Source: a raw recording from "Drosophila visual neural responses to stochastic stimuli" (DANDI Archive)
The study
The authors alter ion channel expression in single cell types of the motion-detection circuit of living fruit flies and ask how the timing of inputs sets the speed tuning of the direction-selective T4 (light edges) and T5 (dark edges) cells. T4 is excited by Mi1 and Tm3 and inhibited by Mi4 and the amacrine cell CT1.

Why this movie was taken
It is one of many recordings made to compare manipulated flies with controls. By its label, this female is a genetic control: CT1 driver, no manipulation. T4 and T5 in the optic lobe express GCaMP6f (brighter when calcium rises). Left: fluorescence, fixed contrast. Right: dF/F against each pixel's 25th percentile in this clip, black -35.8% to white +133.8%, dim pixels damped. It covers 0 to 59.69 s in 195 frames, each averaging 4 raw frames (about 0.31 s, assuming 13 Hz; the series header says 3 Hz), and is only the first 780 of 12762 raw frames. Smoothed 1 px; apparently already motion-corrected, so black margins and jumps can occur; bleaching not corrected. The session included sine-wave gratings, but stimulus times are not stored. Stripes or uniform flicker are probably stray stimulus light. Scale unknown; orientation may be rotated or mirrored.

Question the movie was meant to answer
When and where does calcium change in T4 and T5 neurons of a control fly during a visual stimulus session?

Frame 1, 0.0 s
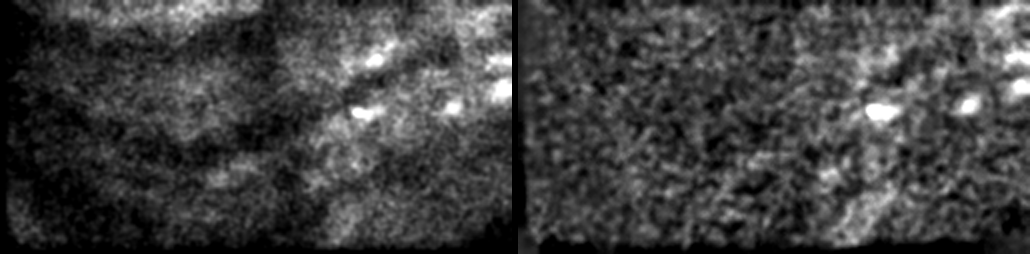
T4 and T5, the fly's first direction-selective neurons, express GCaMP6f here, so brightness reports their calcium. From other work, T4 dendrites lie in the medulla and T5 dendrites in the lobula, each sampling a few neighbouring points of visual space. Their axons end in four lobula plate layers, one per preferred direction. A T4 cell responds when excitation from Mi1 and Tm3 coincides with release from Mi9's glutamatergic inhibition [PMC8891015], and is suppressed by inhibition from Mi4 and CT1, so the timing of these inputs sets the direction and speed it prefers. In this control CT1 is unmanipulated, so the recording gives the normal response against which altered flies are judged.

At the start, calcium is highest in a few sharp places. Several compact foci, clustered in one part of the neuropil, stand well above their own low baseline in dF/F. Bands of labelled neurites in the same part are modestly raised around them, while those elsewhere stay near baseline. High calcium confined to such small spots suggests single terminals or small groups of neurites, probably of cells sharing a patch of visual space, rather than a whole layer responding. Whether they are answering a grating or firing spontaneously cannot be told, because stimulus times are missing and these foci were already active when the clip began.

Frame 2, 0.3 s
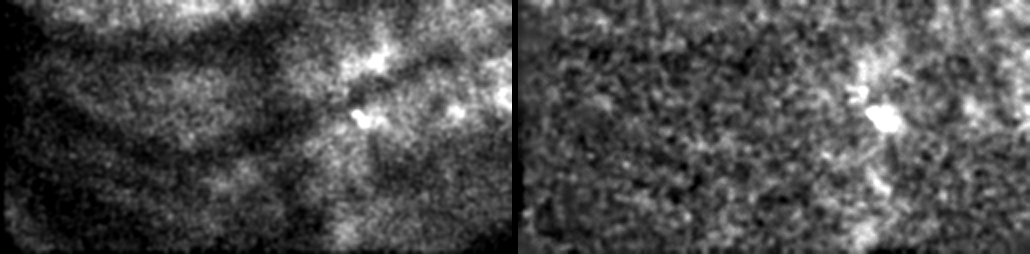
T4/T5 activity broadens here, and mostly within one strip of tissue. The strongest focus stays high and grows larger, and thin processes on either side of it brighten together, so that several neighbouring bands rise in a line running across them. The labelled bands in this part of the neuropil are raised by about a third, while those in the opposite part hardly change. A second focus in the same neuropil and those near the edge of the imaged tissue look weaker in dF/F but remain well above baseline.

A strip crossing several bands is what cells sharing one patch of visual space would produce if their dendrites, axons or terminals at different depths were driven together, since T4 and T5 are arranged as a map of the visual field. That fits a local visual response, although spontaneous activity could be local too.

The tissue has also slipped between these frames, since bands and foci shift together. That explains the main focus's displacement and some thin bright edges. The broadening remains once the slip is allowed for, so most of it is probably calcium.

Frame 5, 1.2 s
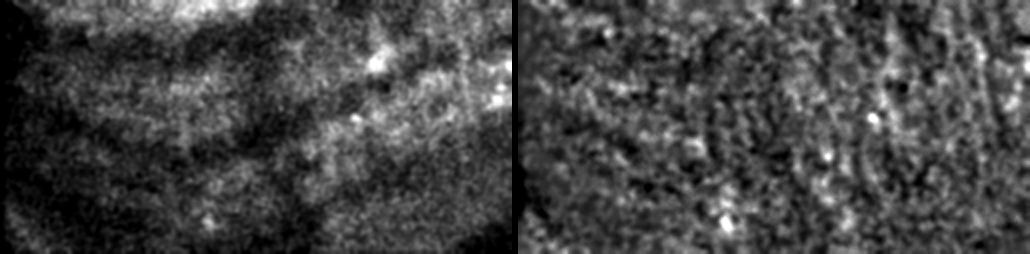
The active T4/T5 processes are clearing their calcium while a separate process, in another part of the labelled neuropil, switches on. The strongest focus shrinks over about 0.9 s and, as it dims, resolves into two adjacent spots. One is gone by 1.2 s and the other remains as a small point. Its earlier breadth was therefore probably at least two neighbouring terminals or neurites active together, not movement alone. The fainter activity around it also fades. This decline probably combines falling calcium entry with GCaMP6f's own slow decay.

The new focus is up by 0.6 s, still strong at 0.9 s and weaker at 1.2 s, while most tissue around it stays near baseline. Such a brief, isolated rise suggests one cell or a few receiving drive at a different time. It could be a local visual response or spontaneous activity, and nothing yet resembles a whole layer responding to a grating.

Thin curved bands in dF/F along the neuropil edges at 0.9 s probably reflect slight tissue movement.

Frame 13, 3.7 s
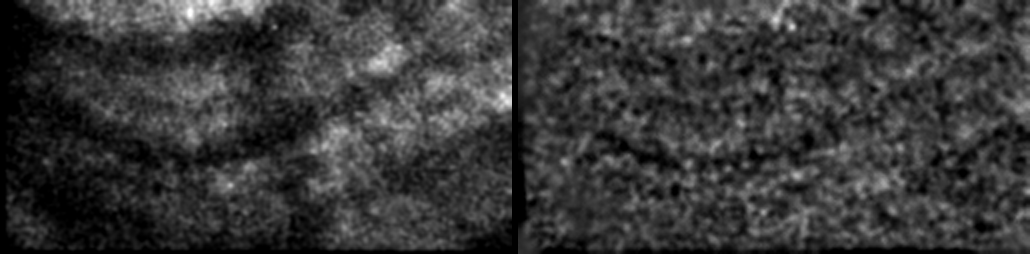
The T4/T5 population falls quiet. The more recently activated process drops out of dF/F between 1.2 and 1.5 s. The strongest site fades more gradually, leaving only a weak trace by about 1.8 s, and the labelled bands around it keep settling until about 3 s. Neither focus returns by 3.7 s. Their cells have probably lost excitatory drive, and GCaMP6f has released its calcium. The tissue also shifts between 1.2 and 1.5 s, so the abrupt loss at the later site could partly be processes leaving the focal plane, but a gradual decline over seconds is hard to explain that way.

The only candidate for new activity is a patch at the cut-off edge of the labelled neuropil, raised at 2.2 to 2.5 s and fading afterward. It may be a brief response in a few neurites, but movement across the image border could mimic it.

The labelled bands, and one compact bright structure between them, stay visible while dF/F is near baseline, so their brightness reflects dense indicator or steady resting calcium rather than a new response. The thin streaks along band edges at 2.2 and 3.7 s fit residual movement. No layer-wide response to a grating appears.

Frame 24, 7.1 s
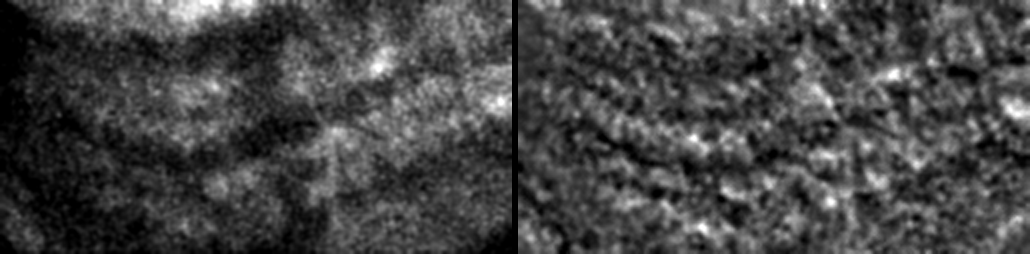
The T4/T5 population stays largely quiet, and most of the change here is the brain moving, not calcium. At 4.3, 4.9, 5.8 and most strongly 7.1 s, paired bright and dark streaks run along the edges of several neurite bands at once, while at 5.5 and 6.5 s dF/F is almost flat again. Tissue sliding under the scan would do this, probably as the fly moves or the brain pulsates; a calcium response should fill a band and fade over several tenths of a second.

Two places could hide real activity. A patch of neurites beside the gap between labelled regions rises at 4.3 and 7.1 s, and the neuropil at the cut-off edge brightens repeatedly, faintly even at 5.5 s, when the streaks are absent. Both are strongest in shifted frames, so weak local responses remain only possible.

The quiet fits T4/T5 cells lacking effective motion drive, but without stimulus times a blank screen cannot be distinguished from an ineffective pattern.

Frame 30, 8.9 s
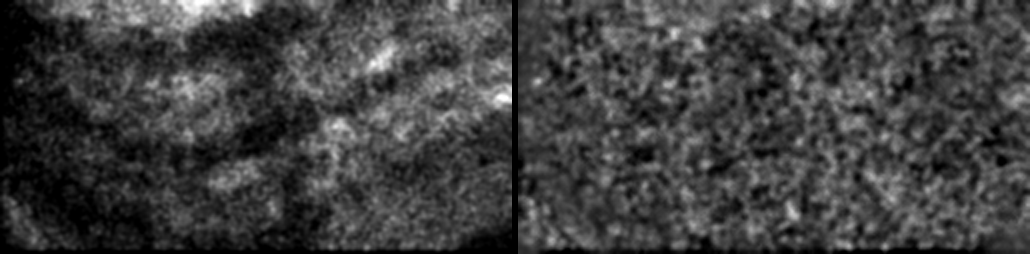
The T4/T5 population stays near resting calcium, and this interval strengthens the case that the preceding bright streaks were tissue movement. They vanish within one averaged frame by 7.4 s, return weakly along the neurite bands at 7.7 and 8.3 s, and are absent again at 8.0, 8.6 and 8.9 s. Calcium rising and clearing across whole bands in every other frame would be unusually fast for GCaMP6f, whereas a brain rocking under the scan would do this easily.

Both candidate responses in the last note now look weaker. The patch beside the gap does not persist once the streaks disappear, and the neuropil at the cut-off edge brightens mainly in the streaked frames, leaving only a faint residue at 8.9 s.

Small isolated spots low in the labelled tissue at 8.0 and 8.9 s lie in different places and last one frame each, so they may be noise. The cells are probably without effective motion drive, whatever is on the screen.

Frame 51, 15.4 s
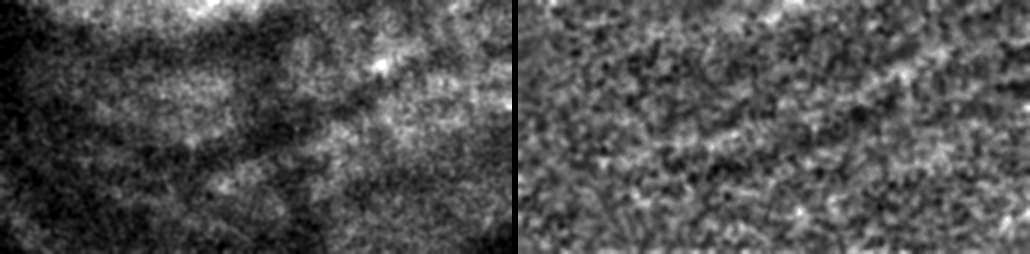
The T4/T5 population shows no sustained local rise for another six seconds or so, yet the whole field slowly brightens. Average dF/F climbs from about 10% at 8.9 s to about 25% at 15.4 s. The dark gaps and the tissue-free margin brighten as well, by a broadly similar absolute amount to labelled bands several times brighter. Calcium would scale with the amount of indicator, so this is probably added light. Other flies in the data set brighten at about the same time, which points to the visual display and makes an unchanging screen unlikely.

One small patch of neurites at the dim outer end of a band is raised at 12.0 s, after a fainter trace further out at 11.7 s. It is gone by 12.6 s. This could be a brief calcium rise in a few neurites, but it lasts essentially one averaged frame.

The paired bright and dark streaks at 9.8 s, faintly at 13.2 and 14.2 s, and again at 15.4 s follow the gap between neurite bands, and at 15.4 s the compact bright structure and neighbouring bands are displaced the same way, so this is brain movement again. The neuropil at the cut-off edge also returns to baseline by 11.1 s, which further weakens it as a responding site.

Such low activity is expected in T4 when excitation through Mi1 and Tm3 is weak, fails to coincide with release from Mi9 inhibition [PMC8891015], or meets inhibition from Mi4 and CT1. The recording cannot separate these causes.

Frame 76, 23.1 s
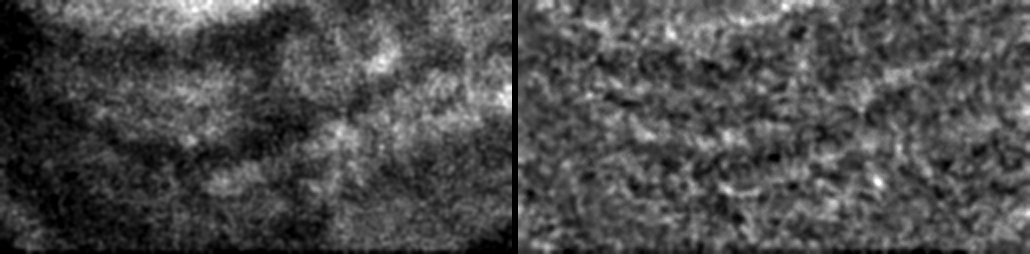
The T4/T5 population shows only tiny, brief candidates for activity over another eight seconds, while the added background light stays high until about 21 s and has begun to fall by 23.1 s. The dark gaps carry it too, so the raised average dF/F, about 25% at 17 to 21 s, is not a population calcium response. None of the early foci is active again. The compact bright structure keeps its fluorescence without its own dF/F rise, again fitting dense indicator or steady calcium.

Two small sites rise while the tissue is nearly still. At 18.5 to 18.8 s a focus appears low in the neuropil, and at 18.8 s it lies on a thin curved process. At 20.0 s another appears on the border of a band facing the gap and is gone one averaged frame later. Each could be one terminal or neurite receiving brief drive, but both are weak.

Thin lines at 17.8 and 20.6 s cut across several bands. The clearest, close to the cut-off edge, was already present in the same place at 11.1 and 12.6 s, so it is probably a labelled process crossing the bands and drifting in and out of focus. Fainter arcs elsewhere may be scan distortion. At 23.1 s, streaks return along several bands while the compact structure looks blurred, as expected when the brain moves. The small spot low in the neuropil then could be a single terminal, but nothing yet shows that it lasts.

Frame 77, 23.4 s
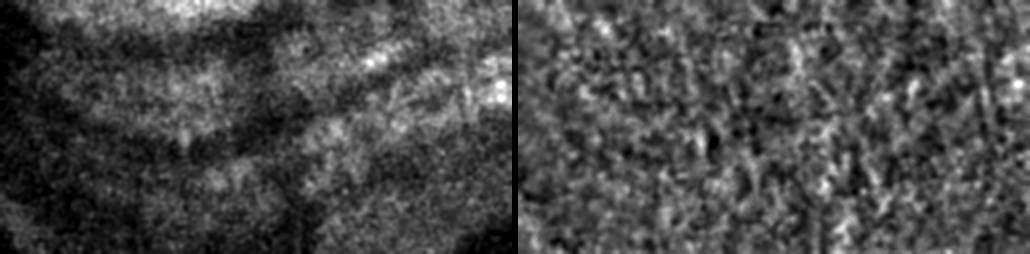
The T4/T5 population shows no convincing calcium response here; the brain has probably moved again, this time in a different direction. The streaks that ran along the neurite bands at 23.1 s are gone after one averaged frame. In their place, short bright and dark pairs lie across the bands, at the side borders of neurites and gaps, as expected if tissue slides along the bands. The compact bright structure is drawn out along its band, fitting movement within the averaged frame rather than calcium spreading to neighbouring cells.

The small spot low in the neuropil at 23.1 s has already faded, so it was probably noise or movement rather than a terminal with a lasting response. A bright focus at the cut-off edge is raised in dF/F and is the best candidate for activity, but labelled neurites sliding into view would look the same. It would have to persist once the tissue settles.

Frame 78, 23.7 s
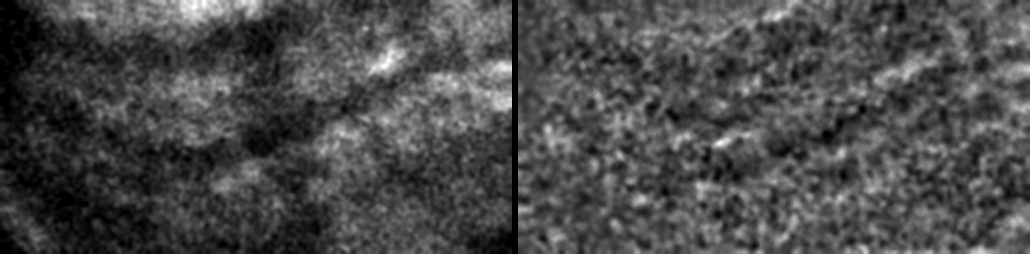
The brain is still moving, and the T4/T5 population shows no convincing calcium rise. The short pairs that lay across the bands at 23.4 s have gone within one averaged frame, replaced by thin bright streaks along the band borders, with darker tissue beside them along the gap. This fits displacement switching from along the bands to across them. The compact bright structure, drawn out at 23.4 s, is rounder again, so its cells probably did not change activity.

The brightest streak, on the neurite border facing the gap, is the best remaining candidate for a local response. Its narrow shape and dark flank fit labelled neurites sliding into formerly dark space better than calcium filling a process, though brief activity there cannot be excluded.

The focus at the cut-off edge has largely lost its dF/F rise, leaving only a weak band, so it did not pass the persistence test and was probably mostly movement.

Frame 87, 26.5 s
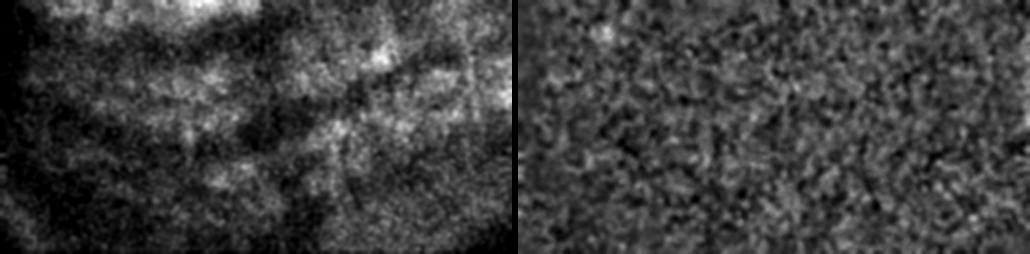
The T4/T5 population stays quiet as the brain movement subsides, with one small site probably active. The streaks along the neurite borders, including the bright one facing the gap, are gone by 24.0 s, within one averaged frame, so that candidate now looks like displacement. The background light continues to fall, and dF/F is nearly flat by 25.5 s, while the compact bright structure stays steady.

A focus on the band border facing the gap, at the place that rose at 20.0 s, is weakly raised at 24.3 s, strongest at 24.6 s, weaker at 24.9 s and gone by 25.2 s, with little tissue movement. A return to the same spot and a decline over a few tenths of a second fit brief calcium entry in one terminal or a few neurites. A fainter patch at the outer margin of the labelled tissue, at 24.0 to 24.3 s, is less certain.

The small focus at the dim outer end of the labelled tissue, seen at 25.8 and 26.5 s, barely exceeds the noise. All of this is local: no layer of T4/T5 cells is responding together.

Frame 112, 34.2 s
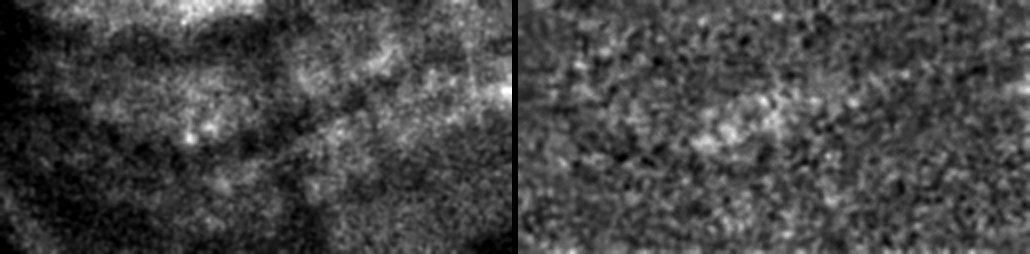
T4/T5 calcium rises repeatedly and in sequence here, the strongest activity since the clip began. The first burst is small. The process that rose at 0.6 s is active again at 28.0 to 28.6 s, and a patch in the band beyond the gap moves outward along the band from 28.6 to 29.5 s before fading by 30.2 s. The tissue is then quiet for about 1.5 s.

The second burst is stronger. The same process more than doubles its fluorescence at 32.0 s. At 32.3 s it is joined by the site that was brightest at 0.0 s, now two adjacent spots, and by smaller foci elsewhere. These fade by 32.9 s as a broad patch forms on the gap-facing border of the opposite band. The patch is strong from 33.2 to 33.8 s and moves along that band, away from its outer end, before becoming fainter and more diffuse at 34.2 s.

Movement is a poor explanation, since the foci exceed anything in the nearby resting tissue and remain when displacement is allowed for. Successive activation along a band is what T4/T5 cells viewing neighbouring points would show as an edge or bar passes. Here the process rises before the other site, whereas at the start that site was already high when the process rose. This could mean motion in another direction, but that is a guess, because stimulus times are missing. The background light also starts rising again during the second burst, which suggests that the display is changing.

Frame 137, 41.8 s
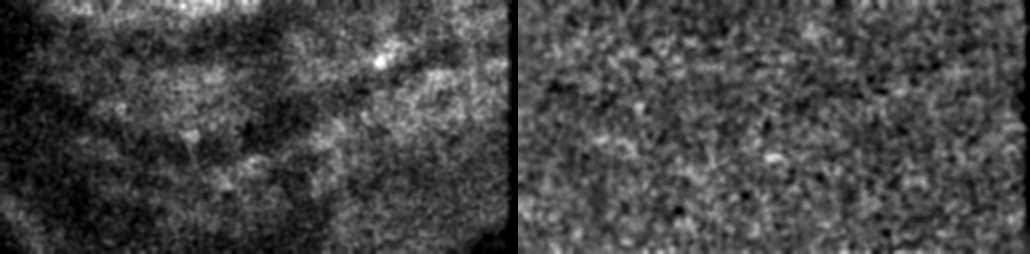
The T4/T5 population returns toward quiet after its burst, with one further local response. The patch along the gap-facing border is nearly gone by 34.5 s. A fall over about half a second from its 33.8 s level fits GCaMP6f clearing calcium once drive stops. One compact spot on that border stays visible in raw fluorescence at 36.6 and 41.8 s without a matching dF/F rise, so it is a resting labelled neurite lying beside the patch rather than the patch itself. The thin process attached to it at 41.8 s is probably part of the same labelled structure.

At the far outer end of the same band, a crescent of neurites rises at 35.4 s, roughly doubles its fluorescence at 35.7 s and has largely faded by 36.0 s. Its growth and fading over three frames, with little else changing, fit brief drive to a few cells viewing another part of the visual field.

After that no site holds a raised signal. The small spot on the opposite border, seen at 36.6 and 41.8 s, does not exceed the noise. Streaks at 37.8 and 38.5 s follow the gap and fit movement. The background light rises again over this interval, in the dark gaps as well as the bands, so the slight lift in average dF/F is probably display light.

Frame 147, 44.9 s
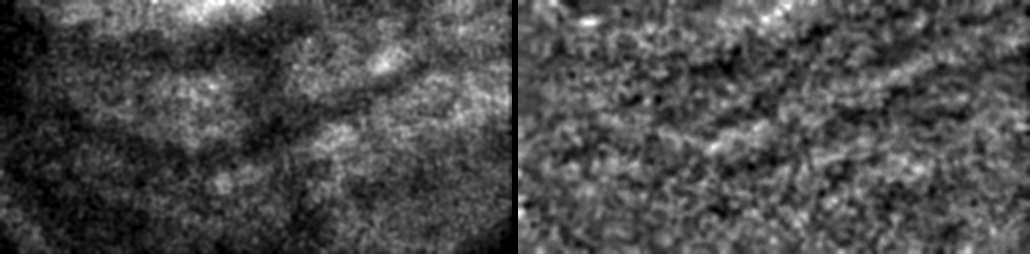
The T4/T5 population stays near resting calcium, then the brain shifts again. dF/F is almost featureless from 42.5 to 43.4 s, apart from the even lift that the background light adds, and the small gap-facing spot of 41.8 s is gone by 42.5 s, as expected if it was noise.

At 44.9 s, bright and dark streaks alternate along several neurite bands at once, after a faint streak at 44.3 s. The compact bright structure is also softer and broader, so tissue sliding across the scan explains this better than simultaneous calcium entry in separate bands. A small focus near the cut-off edge rises too, but must outlast the movement to count as a response.

The thin lines crossing the bands in some frames are probably labelled processes, not light. The one near the cut-off edge at 42.5 s lies where it has appeared since the first quarter of the clip, and the one below the resting neurite at 41.8 s also recurs in place, so both seem to come in and out of focus as the brain shifts.

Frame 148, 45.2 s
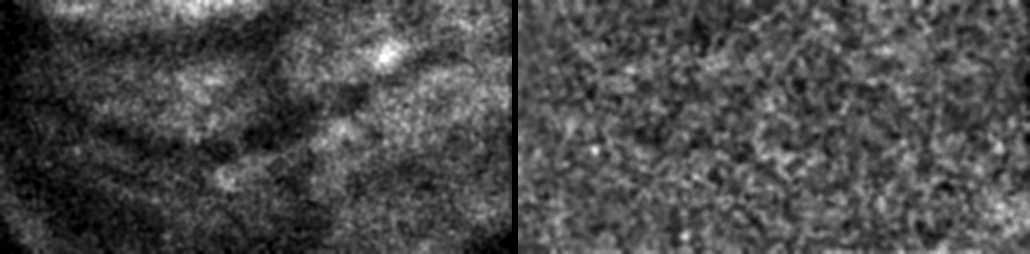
The T4/T5 population is back at resting calcium as soon as the brain settles. The alternating streaks along the neurite bands vanish within one averaged frame, about 0.3 s, leaving dF/F nearly featureless, while the compact bright structure becomes sharp and bright again without a matching dF/F rise. GCaMP6f would probably still show some decaying signal if calcium had entered several bands at 44.9 s, so this supports displacement over a shared response.

The small focus near the cut-off edge has also gone, so it failed the persistence test and was probably movement, although a very brief, weak rise in a few neurites cannot be excluded. A faint patch at the far lower border of the labelled tissue and a few single points barely exceed the noise and would need to recur to count. The cells show no sign of effective motion drive, whether or not a stimulus is on.

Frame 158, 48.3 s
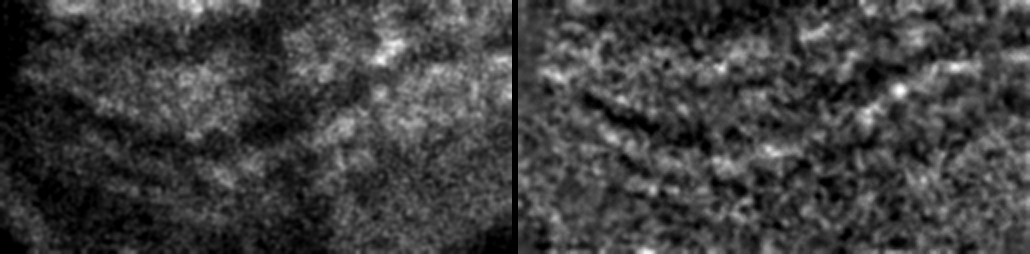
A small group of T4/T5 neurites, or a single terminal, raises its calcium here, one of the clearest local responses in the clip so far. At the outer end of one neurite band, close to the crescent that rose at 35.7 s, a focus absent at 46.8 s is strong by 47.4 s and peaks at 47.7 s at more than two and a half times its resting fluorescence. The rest of the tissue is nearly flat at 47.4 s and only faintly streaked at 47.7 s, unlike the movement seen earlier. A weaker lobe beside the main spot suggests a second branch or a neighbouring cell driven with it.

The focus is down to about twice rest at 48.0 s and leaves a weaker remnant at 48.3 s. This decline over several tenths of a second fits GCaMP6f clearing calcium. The brain shifts at 48.3 s, with bright and dark streaks along the gap, but the remnant is still there when the shift is allowed for. The streaks at 46.2 and 46.8 s also look like movement.

The background light begins to fall in the same seconds, so the display may have been changing. One small site active alone could be a local visual response or spontaneous activity; no layer responds together.

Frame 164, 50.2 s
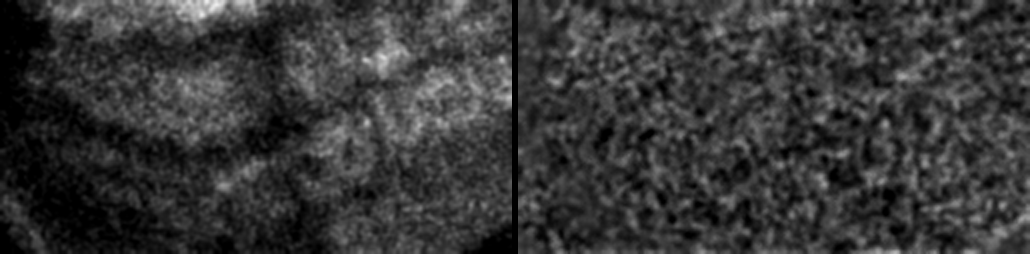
The T4/T5 population returns to resting calcium and stays there for about two seconds. The streaks along the neurite bands at 48.3 s vanish by 48.6 s, within one averaged frame. They return weakly at 49.5 s and as a faint line beside the gap at 49.8 s, and dF/F is almost featureless again at 50.2 s. Such abrupt, reversible changes fit small brain movements rather than GCaMP6f following calcium.

The neurites that probably responded at 47.4 to 47.7 s show no remnant once the tissue settles and do not fire again. Their cells had at most one brief calcium rise, with no sustained or rhythmic drive of the kind a continuing grating might produce.

A small spot within one band at 49.8 s lasts one frame, and points at the lower border appear mainly in streaked frames, so neither counts as a response. The compact bright structure varies in sharpness without a matching dF/F rise, probably through slight focus changes.

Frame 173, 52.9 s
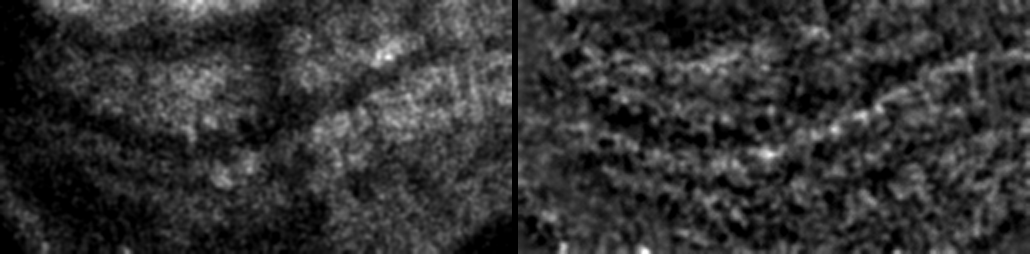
The T4/T5 population stays near resting calcium while the brain moves in at least two bouts. dF/F is almost flat at 50.5 s. Patches then lie across neighbouring bands at 51.7 s, give way to streaks along them at 52.0 s, largely vanish at 52.3 s, and return more strongly at 52.9 s, bordered by dark tissue. Bands brightening and clearing together this quickly fit displacement, probably in changing directions, better than GCaMP6f reporting a shared response.

One small site deserves caution. Where the short bright neurite segment meets the gap, a focus is faint at 51.1 s, recurs at 52.0 s, leaves a weak trace at 52.3 s and is brightest at 52.9 s. This could be a modest calcium rise in a terminal or a few neurites. However, it sits on the segment's edge and is strongest when streaks are present, so labelled tissue sliding into the gap is likelier.

Bright points at the lower image border at 52.9 s probably reflect tissue entering view.

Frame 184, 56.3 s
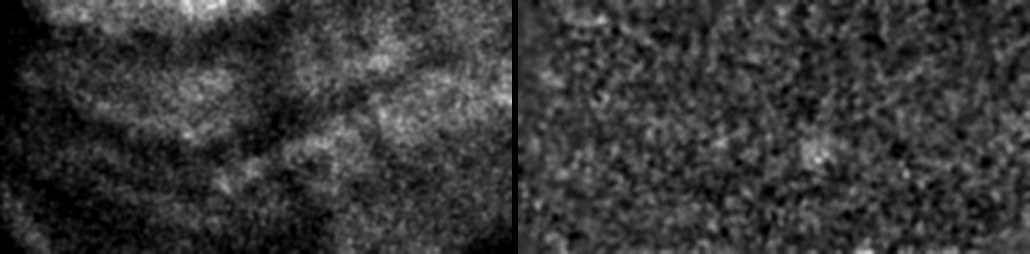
Several small groups of T4/T5 neurites raise their calcium in turn here, while the wider population stays near rest. At 53.5 s a compact focus on the border of one neurite band about doubles its fluorescence, with a weaker cluster beyond the gap. It is weaker at 53.8 s, gone by 54.2 s and back at nearly the same place at 55.1 s. The brain is displaced in both bright frames, but equally so at 52.9 and 54.2 s, when the focus is absent, so repeated calcium entry is likelier than resting neurites rocking into view.

The strongest event lies on the gap-facing border of the opposite band. A site weakly raised at 53.8 s is bright by 54.2 s, spreads into an elongated patch along the border at 54.5 s and weakens at 54.8 s. Little remains at 55.1 s, a compact focus returns there at 56.0 s, and a fainter trace is left at 56.3 s in still tissue. Its growth, gradual fading and return fit repeated drive to one or a few cells. At 55.1 and 56.0 s a further point lights up, one of the pair active at 32.3 s, so those neurites are used again.

Sites on both sides of the gap take turns within about 3 s, as cells viewing different points or preferring different directions would, although spontaneous firing is not excluded. The site flagged at 52.9 s shows no rise of its own once the shift is allowed for, supporting movement there.

